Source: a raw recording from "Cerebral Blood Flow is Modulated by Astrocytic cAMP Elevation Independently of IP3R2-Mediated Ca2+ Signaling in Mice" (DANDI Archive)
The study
The authors ask whether a rise in astrocyte cAMP changes brain blood vessel diameter, and whether this needs calcium release through the IP3 receptor type 2 (IP3R2). bPAC, a bacterial enzyme that makes cAMP under blue light, was expressed in mouse cortical astrocytes by AAV. IP3R2 knockouts, startle and whisker stimulation serve as comparisons.

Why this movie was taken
It is one of several recordings of astrocyte calcium around a blue-light pulse in wild-type and knockout mice; it was not chosen for what it shows. This is an awake male IP3R2 wild-type mouse, 20 weeks old, with bPAC in astrocytes. Somatosensory cortex is seen from above with a one-photon macroscope. Left: fluorescence of a red astrocytic calcium indicator, brighter as calcium rises; vessels are dark and single cells are not resolved. Right: smoothed brightness change from the first 14 s, mid-grey none, black -20%, white +20%. Blue light is on from 14.2 to 15.2 s; an even flash then is light leaking into the camera. The clip is an excerpt (0 to 89.4 s, 150 frames about 0.6 s apart, each averaging 3 raw frames). Blood volume, movement and uncorrected bleaching also alter brightness. Scale not recorded.

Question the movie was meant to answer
Does brightness over cortex or vessels change after the light pulse and, if so, when, where and in which direction?

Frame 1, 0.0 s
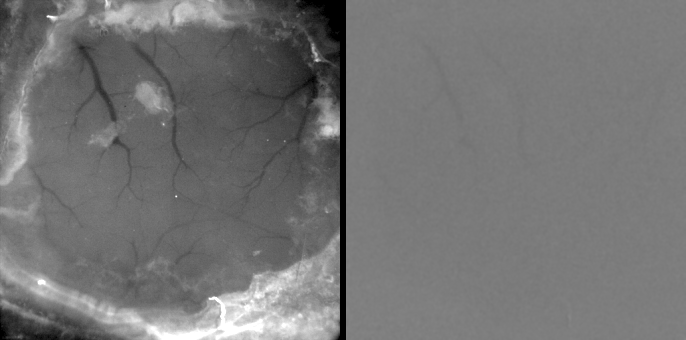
Astrocytes in this awake mouse's somatosensory cortex form a sheet of territories whose endfeet wrap nearly every penetrating vessel, so the same cells contact synapses and vascular smooth muscle. Their diffuse indicator glow, blurred across many cells and depths, fills the window, while branching surface vessels stand out dark because blood carries no indicator and haemoglobin absorbs light. In other work, astrocytic calcium rises mainly when Gq-coupled receptors, such as those for noradrenaline, drive IP3 production and IP3R2 opens the endoplasmic reticulum store. This wild-type animal keeps that route. bPAC will bypass receptors and make cAMP directly, testing whether cAMP raises calcium or changes vessel calibre; dilation should make a vessel darker and wider, constriction the reverse.

The light is still off, and the cortex is at rest: the change map is almost uniformly mid-grey, with no calcium wave or patch of active astrocytes. The whole field is just under 1% dimmer than its 14 s average, and the larger vessels are about half a percent darker again, so they probably hold a little more blood at this moment, as spontaneous vasomotion or a change in arousal could produce. The brain is in its average position, so a sideways shift does not explain this. Arteries and veins cannot be told apart with confidence here.

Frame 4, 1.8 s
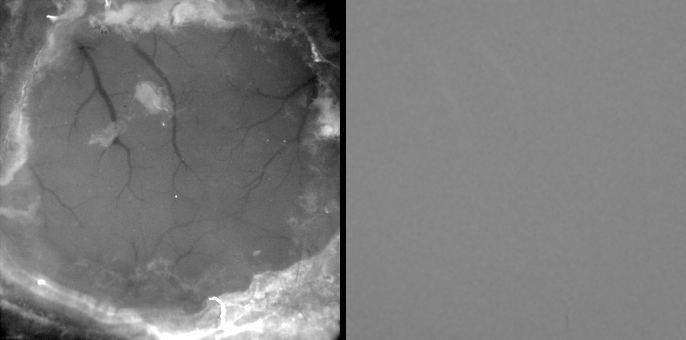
The resting cortex shows a small vascular fluctuation, with no sign of an astrocytic calcium event. The larger surface vessels, slightly darker than average at the start, match the tissue by about 0.6 s and become marginally lighter by 1.8 s. Less absorbing blood in them, through a small fall in volume or calibre, would do this. Spontaneous vasomotion or shifting arousal is a plausible driver, but no vessel visibly narrows. The brain does not move sideways over this interval, so a shift is an unlikely cause; a small focus change remains possible.

The whole field brightens by almost two percent over the same interval. An astrocytic origin is doubtful, because the rise is even and extends over the non-cortical margin; drifting excitation light could explain it, whereas bleaching would dim the signal. bPAC has not yet been driven, so this sets a baseline: changes this small after the pulse could not be credited to cAMP.

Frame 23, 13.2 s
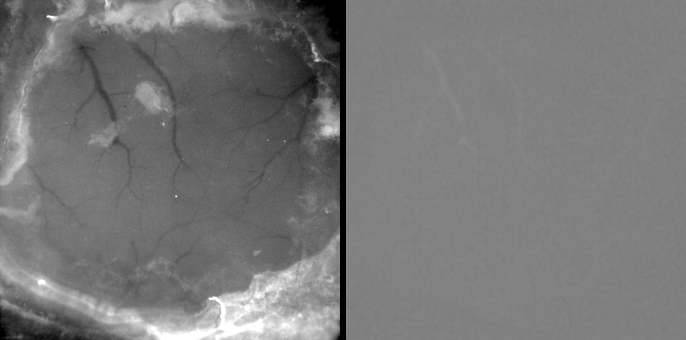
The surface vessels keep fluctuating on their own while the astrocyte sheet stays quiet. The two large vessels and their branches lighten faintly at 7.2 s, are level with the tissue or very slightly darker at 9.6 s, fade into it by 11.4 s, then lighten most clearly at 13.2 s. Less absorbing blood, through a small constriction or fall in volume, would explain this. The slow waxing and waning suits spontaneous vasomotion or shifting arousal, although no diameter change is resolved. The vessels lighten as single bands, without paired light and dark edges, which makes a sideways brain shift less likely; a small focus change remains possible.

The early field-wide brightening has subsided evenly, with no patch or wave of astrocytic calcium, so drifting illumination or bleaching fits better than cell activity. bPAC is still undriven: this vessel lightening precedes the pulse, and any later lightening must clearly outgrow or outlast it to implicate cAMP.

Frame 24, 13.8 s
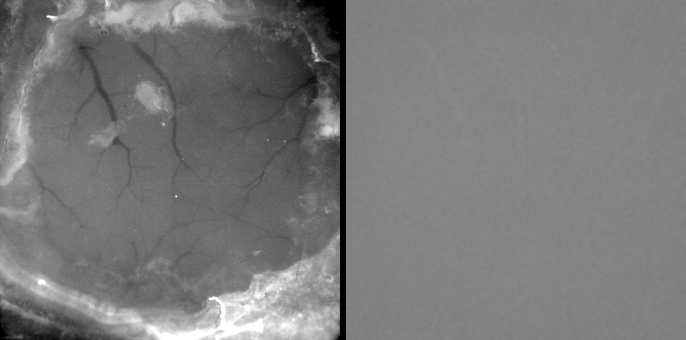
The surface vessels keep most of their lightening just before the light pulse, and the astrocytes remain quiet. Between 13.2 and 13.8 s the vessels themselves brighten slightly further, but the tissue around them brightens a little more, so the trace along the vessel nearest the window edge loses only about a third of its contrast, from roughly 0.6 to 0.4%. The fading is therefore not evidence that blood has refilled them. Slow vasomotion, which in awake mice is studied at cycles of about 4 to 20 s (PMC12361817), can still account for the trace. Pulse or breathing is a rival, because rhythms this fast would be folded into slow changes at one frame every 0.6 s.

The cortex brightens by about half a percent, evenly, with the margin sharing the rise and no patch or wave, so illumination drift or a field-wide blood change explains it at least as well as calcium. With bPAC still undriven, this is effectively the pre-pulse state: astrocytic calcium shows no detectable event, and vessels carry only a weak fluctuation.

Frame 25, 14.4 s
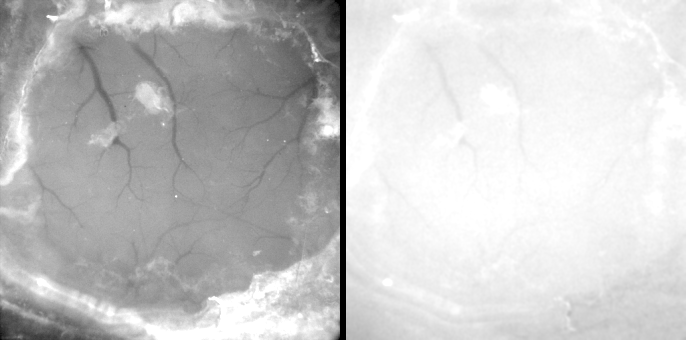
Blue light is now reaching the astrocytes, so bPAC should be starting to convert ATP to cAMP, but the cells' calcium cannot be read during the pulse. The whole field jumps by roughly 11 to 20% within one 0.6 s step. Bone and tissue at the window margin and the pale patches over the cortex brighten too, so this is mainly leaked blue light and perhaps blue-excited fluorescence. A calcium rise through astrocyte stores would not be expected to appear at once in non-cortical margin as well. The rise is nearly even over the cortex, about 18 to 20%, and the pale patches brighten at least as much as the tissue beside them, so it does not follow indicator-bearing tissue.

The large vessels brighten less than the tissue around them, most likely because haemoglobin absorbs blue light strongly. That is not evidence of dilation, since no vessel visibly widens. Any cAMP effect on calcium or calibre must be judged after the light goes off.

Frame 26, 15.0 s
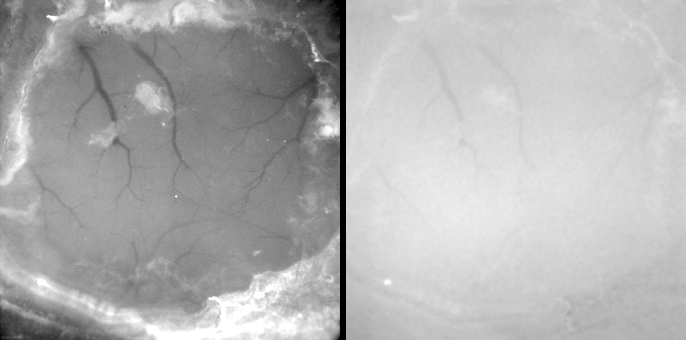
The astrocytes are probably still building up cAMP as the pulse ends, and a cortical signal beyond the leaked light begins to emerge. Brightness falls everywhere at once, to roughly 8 to 16% above baseline. Bone, pale patches and the upper right cortex each lose about a third of their rise, as expected if the blue light switches off partway through this averaged frame.

The lower left cortex loses only about a fifth and stays brightest, near 16%. A fixed beam profile would shrink in step everywhere, so it cannot explain this; something adds about 3% there, either an early calcium rise or indicator brightened by the blue light itself. The large vessels still brighten less than the tissue, as expected from blood absorption, and none visibly widens.

In cultured neurons, cAMP-gated currents peak about 1.2 s after a brief flash on bPAC and take about 10 s to halve (PMC8522238), so cAMP may stay high after the light. A signal that persists in cortex but not in the margin would confirm a cellular origin or a change in the indicator.

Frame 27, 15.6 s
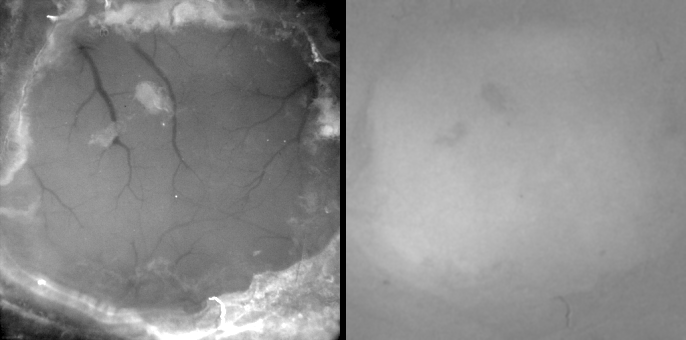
The astrocyte sheet now gives a clear signal that leaked light cannot explain, consistent with a calcium rise beginning during or just after bPAC activation. With the blue light off, the bone margin at the top and lower right falls back almost to baseline, yet cortex stays brighter: about 10% in its lower left part and only about 3% toward the upper right. The pale patches over the cortex, which probably transmit less indicator signal, rise too but by only about two thirds to four fifths as much as the tissue beside them, so they now look darker. The excess therefore mainly follows indicator-bearing tissue.

cAMP could be engaging store release through IP3R2 or another calcium route; this frame cannot say which. Direct photoactivation of the indicator is a serious alternative, since some red indicators brighten after blue light without calcium and others do not (PMC3586699), and the indicator here is not named. A continued rise would favour calcium, an immediate decay photoactivation.

The large vessels have lost most of their contrast in the map, supporting blue-light absorption as its cause during the pulse. No diameter change is visible.

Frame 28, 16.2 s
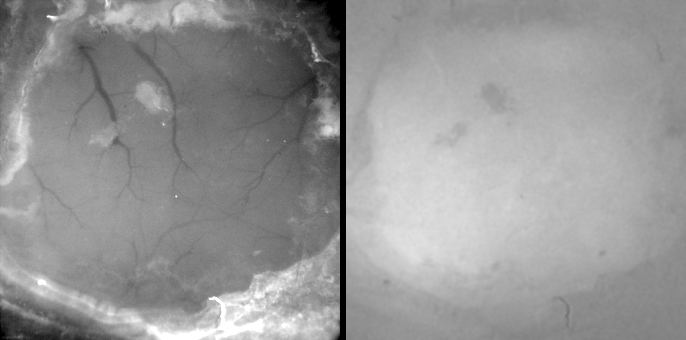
The astrocytes' calcium appears to be climbing across the whole exposed cortex about a second after the light went off. The lower left cortex rises from about 10 to nearly 14% and the upper right from 3 to over 5%, so the growth in darkness is fairly even, about 2.5 to 3.5% everywhere, laid over an unequal excess already present when the light went off. Bone gains only about 1 to 1.5%, so the cortical edge is sharper; the pale patches gain 2 to 3%, slightly less than their surroundings. Growth in darkness argues against simple photoactivation of the indicator for this part of the signal, as that should hold or decay. The earlier, unequal part could still contain photoactivation.

There is no advancing wave front, suggesting many astrocytes were driven together. Accumulating cAMP could do this, perhaps by sensitising IP3R2 stores or opening another calcium route, although in olfactory bulb astrocytes cAMP raised through beta receptors did not raise calcium (PMC13355343). A startle to the flash is a rival: in other work, noradrenaline raises astrocytic calcium across cortex within seconds.

One upper large vessel shows a faint light trace, weaker than before the pulse, and no calibre change is visible.

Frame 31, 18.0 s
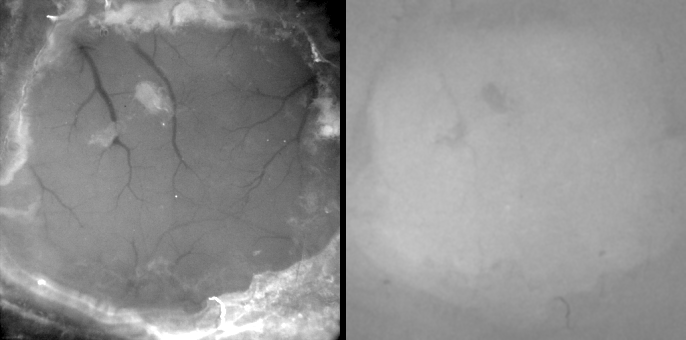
The astrocytes' apparent calcium rise has peaked and is already subsiding, less than three seconds after the light went off. The cortex is near its maximum at 16.2 to 16.8 s, then falls together, by 18.0 s from about 14 to just under 10% in the lower left and from 6.5 to 4.5% in the upper right, a similar share of the peak in each region. Pumping of calcium back into stores or out of the cells could produce this, even if cAMP stays high. Rising blood volume absorbing fluorescence could add to the fall, and recovery of a photoactivated indicator remains possible. The brief, cortex-wide shape suits either a short cAMP-triggered release or a startle response.

At 18.0 s the trunk of the large vessel nearest the window edge turns about half a percent darker than the tissue, and its lower branch and the vessels on the opposite side, already slightly dark, deepen to 0.7 to 0.8%. These last values exceed anything before the pulse. Because the contrast deepens while the tissue signal falls, it is not simply vessels failing to share the calcium signal; a little extra blood would fit. No vessel widens measurably, so dilation is not shown.

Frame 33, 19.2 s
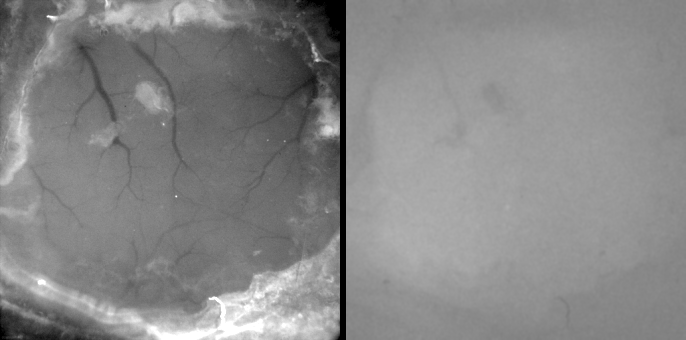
The astrocytes' apparent calcium signal keeps falling across the whole cortex, from just under 10 to about 6.5% above baseline in the lower left over 1.2 s, and the regional differences flatten. Bone loses only about half a percent, so most of this loss is in the cortex rather than in illumination, and the cortical edge and pale patches lose contrast as a result. Calcium pumping into stores and out of cells probably drives it. About half the peak still remains, whereas one photoactivated red indicator recovered halfway in under a second (PMC3586699); that makes photorecovery alone less likely, though indicators differ. bPAC activity and cAMP may well outlast this transient, which would mean that raised cAMP alone does not hold calcium up. Increasing blood absorption or the end of a startle response could also contribute.

The large vessel nearest the window edge stays about half a percent darker than the tissue, its lower branch and the vessels on the opposite side fade somewhat, and the neighbouring large vessel shows almost no trace. The vessel signal is therefore not spreading or strengthening, and no widening is visible, so dilation remains unproven.

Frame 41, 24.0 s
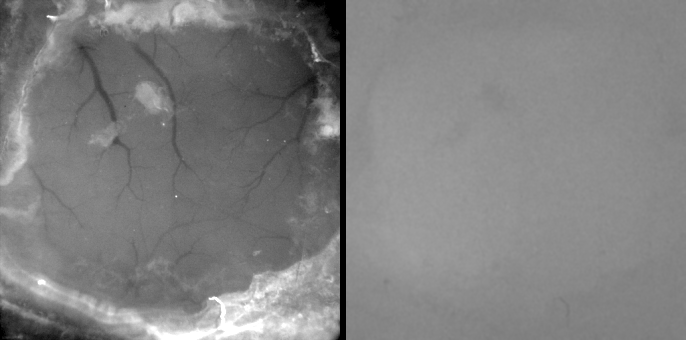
The astrocyte sheet's signal decays toward rest, but a brief second brightening interrupts it. Lower left cortex eases to about 4.6% at 20.4 s, rebounds to about 8% at 21.6 to 22.2 s, then drops to about 4% by 24.0 s. The rebound is nearly even, 3 to 3.7% over all the cortex, with 2 to 2.5% in the larger pale patch and the upper bony margin. It lacks the strong regional difference of the first response, so much of it is probably shared light, blood or movement rather than astrocytic calcium.

The large vessels, still darker than the tissue at 20.4 s on both sides of the cortex, turn lighter than it at 21.6 s and lose this by 22.8 s. Less absorbing blood, from a fall in volume, could lighten vessels and unmask tissue fluorescence; a second calcium release, perhaps with arousal, could add to it. The brain also shifts sideways very slightly at that moment, so a body movement probably contributes to so abrupt a change.

The reversal means that any extra blood in the vessels was brief, and no calibre change is resolved. If cAMP remains high, it is sustaining neither a strong calcium signal nor a visible vessel response.

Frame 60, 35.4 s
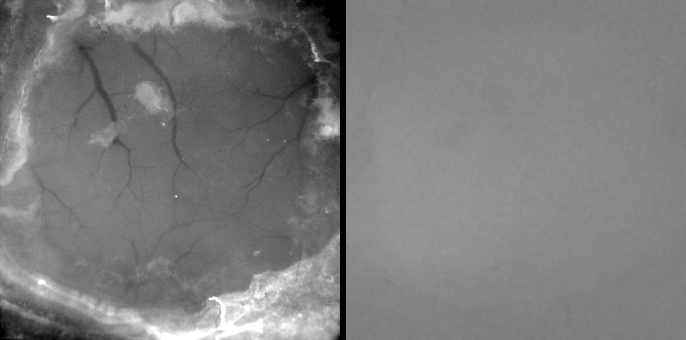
The astrocyte sheet produces another weak rise before settling a few percent above its pre-pulse level, so the response does not end with one smooth decay. Lower left cortex dips to about 2.5% by 25.2 s, climbs over about four seconds to 5.5% at 29.4 s, falls to under 3% by 31.2 s and holds near 3% at 33.6 to 35.4 s. The upper right gains only about 1% and the lower right bone less than half a percent, so this rise is stronger in the lower left, as in the first response, unlike the even drift before the pulse.

A modest renewed calcium release, from lingering cAMP, refilled stores or noradrenaline during arousal, could cause it. Unlike the 21.6 s rebound, it builds gradually and the large vessels lighten barely at all, so movement or surface-vessel constriction is less likely. Falling blood volume in unresolved capillaries remains possible.

The vessel nearest the window edge darkens by about half a percent as the tissue falls at 31.2 s, but this passes within two seconds. No vessel visibly widens or narrows. About 20 s after the light a small excess still remains in the lower left cortex, while the upper right is close to baseline.

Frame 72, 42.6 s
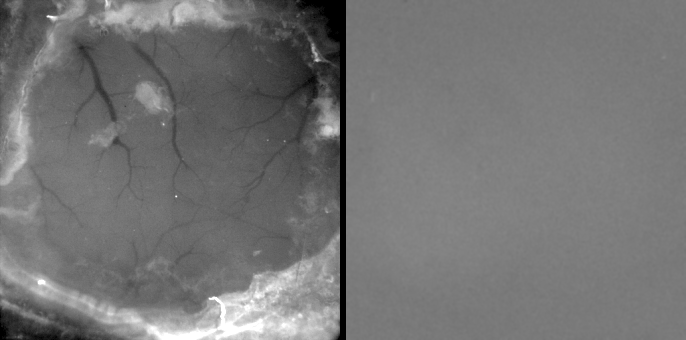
The astrocytes' small residual signal drains away unevenly, bringing the cortex back to about its pre-pulse level some 27 s after the light. Lower left cortex wavers between about 1.5 and 3% above baseline, with low crests at 37.8 and 40.8 s, then falls to near zero at 42.6 s, while the upper right ends perhaps 1% below baseline. The pale patches lose their faint dark outline as the cortex falls to match them, so part of the loss lies in indicator-bearing tissue, as calcium clearance would predict. The margin also dims slightly, so bleaching or illumination drift probably contributes; a small increase in blood volume could too.

The large vessels leave no distinct trace and none visibly widens, giving no evidence of a delayed dilation. Calcium therefore is not visibly held up at this stage, although the lower left is still slightly brighter than the upper right, and the frames cannot show whether cAMP has fallen or the cells have stopped responding to it.

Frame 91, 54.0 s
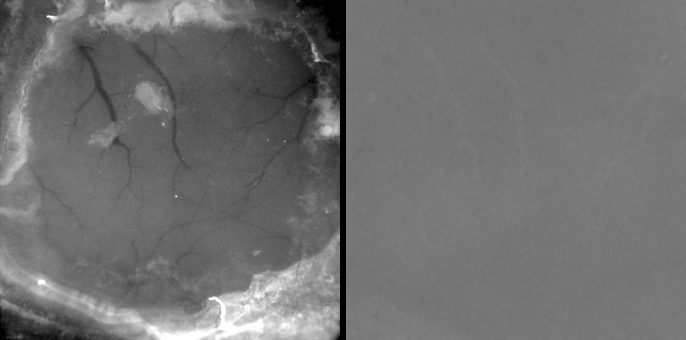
The cortex passes through two small, brief brightenings, at 46.2 and 49.2 s, and then settles below its pre-pulse level. Lower left cortex reaches about 1.5% and then 2% above baseline, falling below zero between and after. Both rises are nearly even: the upper right gains as much, or almost as much, and the upper margin about two thirds of it. The large vessels lighten beyond the tissue at both peaks and again at 51.6 s. A brief fall in blood volume or a shared light change could therefore explain most of each rise, with at most a small calcium release on top.

By 54.0 s the field, margin included, lies about 1 to 2% below baseline, which suits bleaching or illumination drift better than calcium falling under its resting level. The lower left cortex has also lost most of its lead over the upper right, from about 2% at 49.2 s to about half a percent, so the last trace of the regional response is fading.

Against the dimmer tissue the large vessels stand out faintly light from 51.6 s. Less absorbing blood is possible, but the trace waxes and wanes and no vessel visibly narrows, so spontaneous vasomotion or arousal remains more likely than a late cAMP effect.

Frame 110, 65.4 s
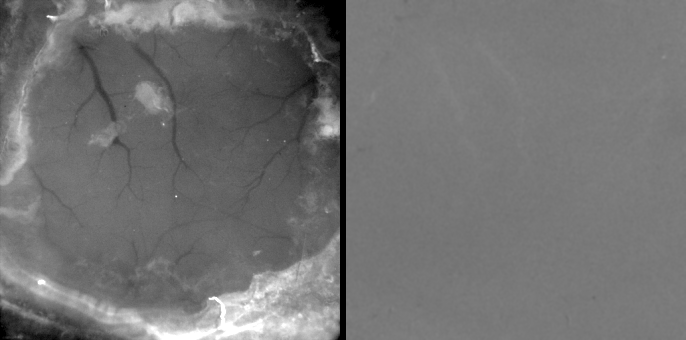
The cortex's main events here are brief vascular ones, while the astrocytes' calcium stays near rest. At 57.6 to 58.2 s the large vessels on both sides and several finer branches lighten together, by up to about 1% in the vessel nearest the window edge, more clearly than before the light pulse. The cortex rises by about 1% at the same time but only back to baseline, and the upper margin follows. By 59.4 s both changes have largely gone. A second, slightly weaker lightening of the same vessels comes at 64.2 to 64.8 s, with a smaller, equally even tissue rise.

A short fall in blood volume could cause both, by absorbing less light in the vessels and unmasking tissue fluorescence. They resemble the lightenings at 46.2 and 49.2 s, which followed each other at roughly three-second spacing, so arousal, movement, vasomotion or a folded-in breathing rhythm is a likelier driver than a cAMP effect 40 to 50 s after the pulse. A small focus change could contribute, and no vessel visibly narrows.

Between and after these episodes the field wavers about 1 to 2% below baseline. Bleaching or illumination drift explains this better than calcium, and nothing suggests a sustained calcium response in astrocytes.

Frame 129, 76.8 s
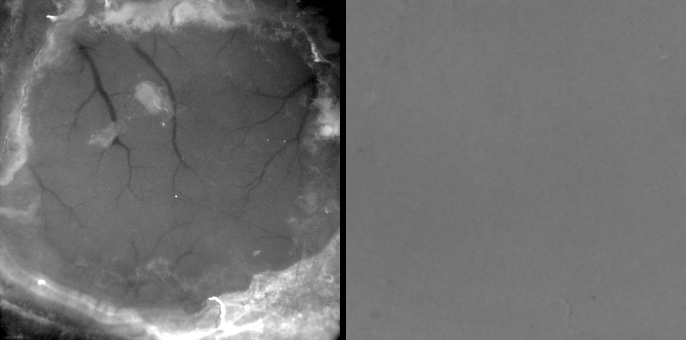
The cortex goes through another brief vascular episode, its strongest so far, while astrocytic calcium shows no convincing event. After only faint vessel traces from 66.0 to 72.0 s, the large vessels on both sides and their finer branches begin to lighten at 72.6 s and peak at 73.8 s, by about 1.4% along the vessel nearest the window edge, more than at 57.6 s. By 75.0 s mainly that vessel and its branches keep a trace, and by 76.8 s the vessels match the tissue.

A short loss of absorbing blood would explain this, probably with arousal or movement. The tissue gains only 1 to 1.7%, evenly, and the upper margin gains as much, so calcium release is not needed. The brain shifts sideways very slightly at 73.2 s, so movement probably contributes; no vessel visibly narrows. The recurrence of these episodes, strongest about a minute after the pulse, argues against a fading cAMP effect.

The field ends evenly about 1 to 2% below baseline, consistent with bleaching or illumination drift, with no sustained astrocytic calcium response.

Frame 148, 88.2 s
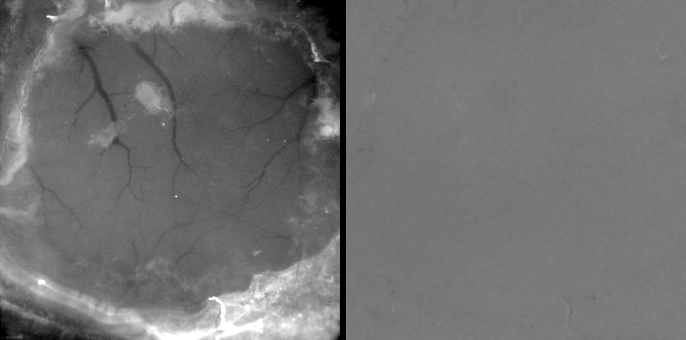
The cortex passes through another vascular episode, longer and less abrupt than the last, while astrocytes show no convincing calcium change. The large vessel nearest the window edge lightens from 79.2 s, its neighbour and branches join by 82.8 s, the traces weaken at 84.0 s and are strong again at 84.6 to 86.4 s. They nearly vanish by 88.2 s. A fluctuating loss of absorbing blood, then refilling, would explain this, probably through vasomotion or arousal. The brain shifts sideways briefly at 84.6 s but is back by 86.4 s while the vessels stay light, so movement alone is a poorer explanation here than at 73.8 s.

The tissue rises from about 2% below baseline to between about 0.7% below and baseline. The gain is even, about 1.2 to 1.6%, and the upper margin gains almost as much, so unmasked fluorescence or a shared light change fits better than calcium release, although a pale patch lags slightly. No vessel visibly narrows, and both signals subside, so more than 70 s after the pulse the tissue shows no sustained cAMP effect.

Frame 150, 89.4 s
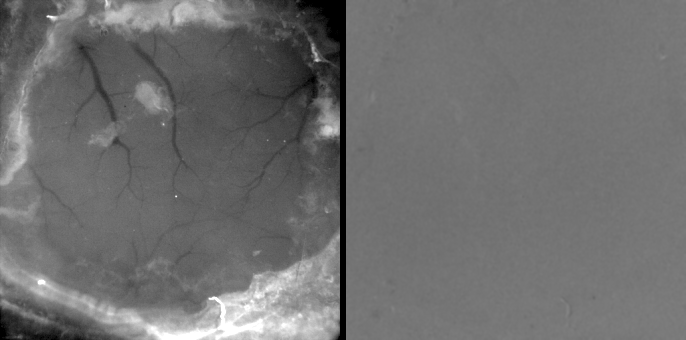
The cortex ends close to rest, with no new astrocytic calcium event. The field dims evenly by up to about 1%, to roughly 2% below baseline, and the margin shares this, so illumination drift or bleaching fits better than calcium falling.

The two large vessels now differ very faintly: the upper part of the neighbouring vessel is slightly darker than the tissue from 88.8 s, while the one nearest the window edge keeps a trace of lightness at 89.4 s. Slightly more blood in one and less in the other is possible, but so is a small brain shift, and traces this weak were present before the light.

Overall, the clear post-pulse change is the cortex-wide rise peaking at 16.2 to 16.8 s, probably calcium, with smaller rebounds. No dilation or constriction is resolved, and the vessel fluctuations resemble spontaneous activity. One wild-type recording cannot separate cAMP from startle or indicator photoactivation, nor show that IP3R2 is needed.

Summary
Astrocytes contact synapses and wrap vessels with endfeet, so their second messengers could affect vascular tone. bPAC makes cAMP without receptor activation, and the red indicator reports whether calcium follows. Before the light, the astrocyte sheet stayed quiet while surface vessels fluctuated weakly, most clearly at 13.2 s. Leaked blue light dominated at 14.4 to 15.0 s, but by 15.0 s the lower left cortex already kept about 3% more than the leak predicts. At 15.6 s the bone margin returned almost to baseline but the cortex stayed bright, by 10% in its lower left and 3% in its upper right. A further, nearly even 3.5 to 4% then built up in darkness, to about 14% and 6.5% at 16.8 s. This rise probably reflects astrocytic calcium, at least in part. Half was gone by 19.2 s, presumably as calcium was pumped into stores or out of the cells. An even rebound followed at 21.6 to 22.2 s, then a regional one at 29.4 s; the lower left reached baseline at 42.6 s. Vessels lightened briefly and repeatedly until 86.4 s. The field ended about 2% below baseline, much of the margin included, suggesting bleaching or illumination drift.

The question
The movie answers this partly. Cortical brightness rises after the pulse: the excess is clear at 15.6 s, peaks at 16.2 to 16.8 s, is strongest in the lower left, and has fallen to 4% there by 24.0 s. Continued growth in darkness and a decay over more than two seconds favour calcium over simple indicator photoactivation, but cannot exclude photoactivation in the early, unequal part, or startle. In a startle session of the same mouse the bleaching-corrected brightness never changed by more than about 0.6%, which weakens startle, although stimulus times are not stored. Vessels darken by 0.5 to 0.8% at 18.0 to 20.4 s, in some beyond the pre-pulse range, then lighten at 21.6, 46.2, 49.2, 57.6, 64.8, 73.8 and 82.8 to 86.4 s. From about 48 s they stay on average 0.2 to 0.5% lighter than the tissue, more than bleaching alone gave in the startle session, but a second pulse session of this mouse showed less. Averaged diameters of three vessels stayed within about 3% of baseline. A change near 2%, as in two vessels after 54 s, is at the limit of this measurement. The movie therefore neither shows nor excludes small cAMP-driven dilation or constriction. One knockout recording reached about 4.5% in its lower left, similar to the weakest of the other wild-type pulse recordings examined and below the rest, so the need for IP3R2 is not settled here.

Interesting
1. The early rise is stronger in the lower left than the upper right cortex. The same gradient appeared in all five pulse recordings examined, the knockout included, so a shared beam or injection geometry is likelier than a property of this animal's astrocytes. The gradient is certain, its cause is not. Moving the beam and mapping both proteins in tissue sections would help.

2. The signal halves in about two seconds, although cAMP-gated currents driven by bPAC take about 10 s to halve in neurons (PMC8522238). Store depletion, desensitisation or a brief startle could explain this, and refilled stores or arousal the regional rise at 29.4 s. Blue light also brightens some red indicators directly (PMC3586699). The decay is clear, its mechanism speculative. A cAMP sensor, pupil tracking, noradrenergic blockade and a bPAC-free light control would separate these.

3. Vessels lighten together, often about every three seconds, as tissue and upper margin brighten evenly. Falling blood volume or a shared light change may mimic calcium rises, as probably at 21.6 s. The recurrence is fairly certain; at 21.6, 73.2 and 84.6 s a slight brain shift suggests movement. Simultaneous haemoglobin reflectance, a calcium-insensitive fluorophore, motion tracking and two-photon diameter measurements could test this.

